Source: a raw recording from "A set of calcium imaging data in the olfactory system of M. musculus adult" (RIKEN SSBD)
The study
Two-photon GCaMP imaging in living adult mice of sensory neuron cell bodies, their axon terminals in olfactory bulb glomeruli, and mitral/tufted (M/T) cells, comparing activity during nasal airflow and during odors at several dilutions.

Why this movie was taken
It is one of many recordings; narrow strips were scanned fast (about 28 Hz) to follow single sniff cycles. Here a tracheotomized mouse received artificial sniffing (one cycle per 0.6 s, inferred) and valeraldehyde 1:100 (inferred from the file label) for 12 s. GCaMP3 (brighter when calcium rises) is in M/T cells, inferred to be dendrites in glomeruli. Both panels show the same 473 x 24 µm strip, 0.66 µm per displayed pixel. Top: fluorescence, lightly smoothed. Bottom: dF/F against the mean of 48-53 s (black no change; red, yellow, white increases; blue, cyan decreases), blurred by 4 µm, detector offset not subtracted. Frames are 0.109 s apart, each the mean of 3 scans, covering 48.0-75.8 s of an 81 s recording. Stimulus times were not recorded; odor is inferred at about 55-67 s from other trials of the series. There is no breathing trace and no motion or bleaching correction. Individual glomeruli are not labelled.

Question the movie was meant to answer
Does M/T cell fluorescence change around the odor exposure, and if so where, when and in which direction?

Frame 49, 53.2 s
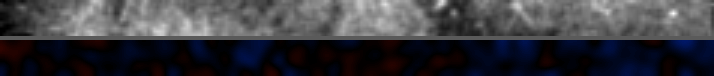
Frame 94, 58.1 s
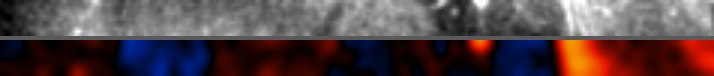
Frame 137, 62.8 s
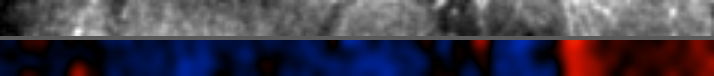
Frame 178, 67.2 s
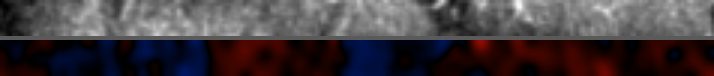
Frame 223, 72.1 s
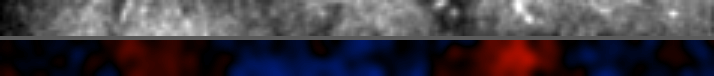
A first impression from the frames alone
Suppression may be the removal of airflow-driven activity rather than a drop below a silent baseline. During odor the two suppressed territories stay steadily low at most sampled phases, and the notes found their sniff ripple cut to about half or less. The gap-side tufts keep dipping every pump cycle, so the airflow was still pacing the bulb. Resolvable processes and bright specks in both territories are faint during odor and stand out again from 67.2-68.6 s. Mean and ripple falling together, by only 6-10%, is what one expects if part of the resting calcium was itself airflow-driven and the odor cancels that drive. If so, the suppression depth should be set by how strongly airflow drives each glomerulus. That link is an inference.

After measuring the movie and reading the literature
Odor dims two glomeruli and flattens their sniff ripple
In four of four trials in one mouse, two patches of olfactory-bulb output-cell fluorescence got about 4-9% dimmer during an odor while their pump-locked flicker fell by roughly half to three quarters, but the recording with the pump stopped that would show whether lost airflow drive causes the dimming is missing, and afterwards brightness rose more than flicker did.

The test that would settle this, the same strip with the pump stopped, is not in any movie offered. A second test, many glomeruli with different airflow ripple, is not available either; the few here argue against a simple rule. What follows is one strip, one mouse, one odor.

Each pump stroke makes mitral/tufted fluorescence rise and fall in many glomeruli even without odor. The reader proposed that glomeruli that dim during valeraldehyde are losing this airflow-driven part of their resting signal.

The observation holds in 4 of 4 trials and both territories. In movie 19 the patch falls 8.8% while its ripple shrinks from 7.8 to 2.1 points; the strip beside the bright band falls 6.4%, ripple 7.9 to 3.4. Ripple ends below half in 7 of 8 territory-trials. The gray panel, which uses neither the colour map nor the baseline, shows the same in 8 of 8. Gap-side tufts keep most of their ripple, so the pump was working. Averaging three scans dampens ripple by about 5% in all windows alike, so processing did not make the effect.

The cause is not settled. For an airflow share, mean and ripple fall together, residual ripple keeps nearly its phase, and pixels with more ripple in two trials dim more in the other two, though shared signal fraction contributes. After odor, the strip's ripple rises above its earlier level in all four trials as its mean rebounds, which also favours a link.

Against airflow removal as the whole story, the rebound brings too little ripple. Extending each trial's own relation between mean and ripple predicts more than the upper 95% bound in 8 of 8 territory-trials, narrowly in two for the strip (arithmetic on; slope error ignored). The patch also dims more slowly than it loses ripple in 3 of 4 trials, but not in trial 16, and light from an excited neighbour may blur this. Gap tufts, with twice the ripple, change by only -5 to +1%. Indicator kinetics allow anything from 2% to 13% of mean to accompany the lost ripple, so depth decides nothing.

The likeliest account is reduced net drive, with an airflow-locked part and a part that does not scale with it. A separate rebound added at odor offset would weaken this. Whether the site is receptor, glutamate input or local inhibition was not tested.

The nearest opened paper, PMC8059884, already ties suppression to reduced glutamate input; PMC13116878 shows airflow feeding basal activity. What may be new is only that mean and ripple come apart after odor, and the probable source paper could not be read.

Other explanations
Cause and site are different questions, so the probabilities below overlap with the best reading.
(1) Airflow removal alone, down to a silent floor (the reader's reading): about 20%. For: joint fall in 8 of 8; C's ripple rises with its rebound; magnitude possible. Against: ripple rises too little at rebound, gap tufts, A's slow onset in 3 of 4. Rescued if the rebound is a separate process added at odor offset.
(2) Site: lateral or feed-forward inhibition from excited neighbours, about 35%. For: excited neighbours, overshoot. Against: A is deepest in trial 19, where band and B are weaker than in 16 and 17. No test available.
(3) Site: receptor-level inhibition or reduced glutamate input, about 35%. For: sharp borders, fast onset in C, published precedents. No sensory-axon or glutamate imaging of this strip.
(4) Indicator nonlinearity compressing ripple at low calcium, about 15% as a contributor. Not testable here.
(5) Motion, focus, bleaching or haemodynamics: under 5%. Against: opposite signs side by side, sharp reversal at about 67 s, whole-strip shift SD 0.2 µm or less.
(6) Processing: under 5%. Three-scan averaging passes 0.946 of a 1.67 Hz ripple in every window; the 4 µm blur mixes borders only; the 48-53 s baseline shifts the mean but not the ripple; the gray panel repeats the result. The 48-75.8 s excerpt does hide any earlier pump-off period and the full post-odor recovery. Compression and colour-map inversion limit precision.

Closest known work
Nearest: PMC8059884 (opened). M/T calcium suppression usually comes with reduced glutamate signal in the same glomerulus, read as reduced excitatory drive. Same: glomerular suppression of ongoing activity. Different: calcium paired with glutamate; no comparison of pump ripple with depth in the passages read.
PMC13116878 (opened): basal glomerular activity is partly airflow-driven, plugging a nostril lowers it, and it permits graded decreases to odor. Different: awake, ratiometric sensor, no odor-versus-ripple test in the passages read.
PMC6597857 (opened): artificial inhalation; M/T GCaMP6f suppression rare, detection depends on baseline activity; 0.25 Hz somata.
PMC7378796 (opened): sniff-locking without odor. PMC3432043 (opened): respiration-locked M/T discharge reflects afferent input and changes with odor. PMC3610170 (opened): clean-air sniff transients sum into the mean. PMC7335155 (opened): inhibitory and antagonistic odor effects in sensory neurons.
Not opened: PMC5179112, PMC3166066.
Left as possibly new: only the observation that mean and ripple do not scale together after odor, and the unread source paper could contain it.

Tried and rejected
Withdrawn on rechecking: the general claim that brightness changes after odor without ripple changing. It fits A only roughly and not C, whose ripple rises.
Cycle-pair regression of mean on ripple without odor: unstable (A r 0.53 pre, -0.21 post, -0.07 combined; C 0.36, 0.26, 0.61), intercepts -16.6 to +9.1; no floor claimed. The C combined and A pre values favour coupling.
Kinetic floors: too dependent on drive shape and decay.
Ripple against depth over columns: rho -0.35 (all 39), 0.01 (11 suppressed), -0.83 (six A+C columns, not independent).
Whole-territory pixel correlations (-0.76 to -0.92) include border dilution, hence the interior split-trial test.
A-side sub-window registration failed in trials 16 and 17 and was not used.

